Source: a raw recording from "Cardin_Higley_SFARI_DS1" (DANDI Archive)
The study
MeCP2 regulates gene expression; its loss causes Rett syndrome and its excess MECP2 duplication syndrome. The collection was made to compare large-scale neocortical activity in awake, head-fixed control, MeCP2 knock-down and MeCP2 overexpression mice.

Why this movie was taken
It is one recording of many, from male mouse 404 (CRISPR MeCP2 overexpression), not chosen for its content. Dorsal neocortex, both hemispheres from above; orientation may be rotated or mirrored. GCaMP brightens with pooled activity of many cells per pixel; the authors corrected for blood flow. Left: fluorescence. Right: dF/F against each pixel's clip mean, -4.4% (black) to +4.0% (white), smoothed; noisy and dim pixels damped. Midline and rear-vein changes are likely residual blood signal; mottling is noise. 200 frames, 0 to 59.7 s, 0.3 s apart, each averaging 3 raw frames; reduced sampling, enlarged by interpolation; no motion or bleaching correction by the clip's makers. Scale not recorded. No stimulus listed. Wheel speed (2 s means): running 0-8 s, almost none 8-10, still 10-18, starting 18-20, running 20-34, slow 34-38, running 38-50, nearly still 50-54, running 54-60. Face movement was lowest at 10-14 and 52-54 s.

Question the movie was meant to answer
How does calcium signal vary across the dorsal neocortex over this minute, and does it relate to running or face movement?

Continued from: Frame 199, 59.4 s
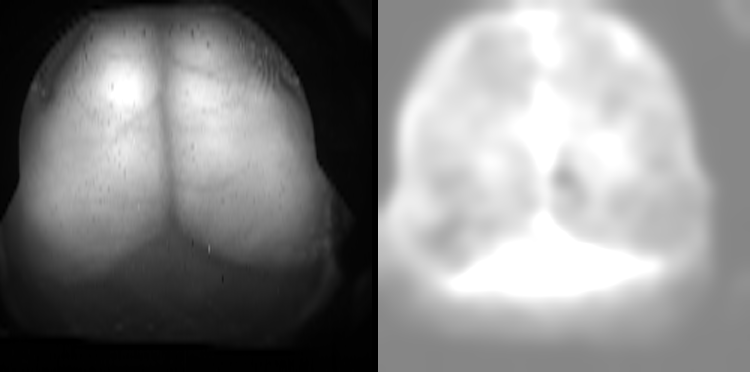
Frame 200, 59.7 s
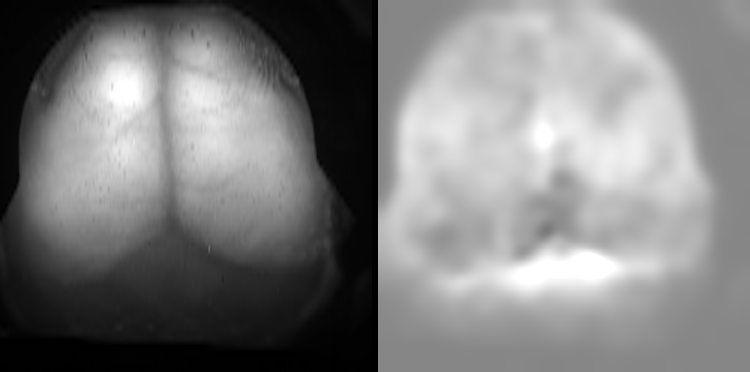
Dorsal neocortex keeps most of its broad rise as the clip ends, while much of the vascular component fades. The venous junction swings from very bright to only slightly above its mean and the bright posterior band shrinks, yet frontal, central and lateral cortex stays raised by about 2% in both hemispheres. This separation supports some real activity, probably in motor and somatosensory areas, driven by limb feedback and arousal during running, though one frame cannot establish how long it lasts.

Retrosplenial and medial visual cortex falls furthest, to about 1% above its mean, and a small posterior spot opposite the earlier leader falls to a similar level, while most posterolateral cortex remains raised. Unlike at 44.4 s, the gain is weighted forwards and to the sides. Weaker visual drive could explain this, but loss of spillover from the bright veins is as likely. Central cortex, especially in the earlier leader (about 3%), is still among the highest areas, although the paired patches now merge with raised neighbours.

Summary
Dorsal neocortex pools thalamic, callosal and neuromodulatory input, and GCaMP reports the resulting firing of many cells with a lag. In this mouse, cortex moved repeatedly between brief broad rises and lows instead of holding one level. During the first run it rose at 3.0 s, led by a lateral patch in one hemisphere, fell to a deep low at 4.5 s, and rose again at 5.4-6.0 s, led by nearly the mirror patch. It sank after running stopped (11.1 s), yet the first lateral territory became active alone at 14.4-14.7 s while the mouse was still. Activity rose bilaterally around the next run onset (18.3-18.6 s), strongly at 21.0 s, and again at 28.5-30.0 and 31.5-32.1 s, but was near average at 33.6 s, still running. Patterned lows came with slowing or near-stopping at 36.0-36.3, 50.7 and 53.4 s. Further rises followed at 38.4, 44.1-44.4, 54.6-55.2 and 59.4-59.7 s. Midline and rear-vein swings, probably mainly residual blood signal because the brain barely shifted sideways, inflated several events, especially those at 15.6, 44.1 and 59.4 s. The rise at 54.6-55.2 s came while the rear veins were dark, so it is among the best evidence for neural activity.

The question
Partly. Calcium signal varies mainly as bilateral rises and falls lasting about a second or less to a few seconds, with added regional patterns: lateral, central, posterior and frontal areas sometimes change separately. In 2 s averages, cortical signal follows running moderately (correlation about 0.5) and face movement about 0.65, but the face relation rests largely on the three quietest bins, when the mouse was also still, so the two cannot be separated. Central and posterior cortex follows running (about 0.5-0.6); medial frontal cortex hardly does. Running does not hold cortex high: it fell about 2% below its mean at 4.5 s and over 1% at 45.9 and 56.4 s in mid-run, and was raised at 15.6 s while still. The rear veins also follow running (about 0.7), here, in another recording of this mouse and in one control mouse, so some of the slow running effect, particularly in posterior cortex, may be blood. In other mice, draining and dural veins lose blood as running starts (PMC11931294). One animal cannot show an effect of MeCP2.

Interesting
1. Lateral territories fire on one side at a time: one hemisphere at 2.4-3.0 s, nearly the mirror site opposite at 5.4-5.7 s, and the first again at 14.4-14.7 s, when the mouse was still. The sides differed by 2-3%, with little change at the partner at first. One-sided whisker contact or sound could do this, or spontaneous recurrent firing. Fairly sure it is neural, unsure of cause. Test with video of both whisker pads, sound recording and sensory mapping.

2. Paired central areas, probably limb or trunk somatosensory cortex, fell at 11.7-12.0, 36.0 and 50.7 s, around stops or slowing, and rose at 38.4 and 54.9 s as running resumed. Loss and return of limb feedback could explain this, or changing arousal. Moderately sure of the pattern, less of its cause. Align many stops and starts with paw and pupil video, map limb cortex, and compare a calcium-insensitive channel.

3. Frontal and posterior cortex separated repeatedly: frontal areas were raised alone at 16.5 s, stayed slightly raised as posterolateral cortex fell at 36.0 s, rose at 51.9 s over a central low, and stayed low as central and visual cortex rose at 54.9 s. Motor and sensory networks may be engaged separately, though blood signal or movement could contribute. Low to moderate confidence. Test by correlating regions after motion and blood correction, in light and darkness, across control and overexpressing mice.

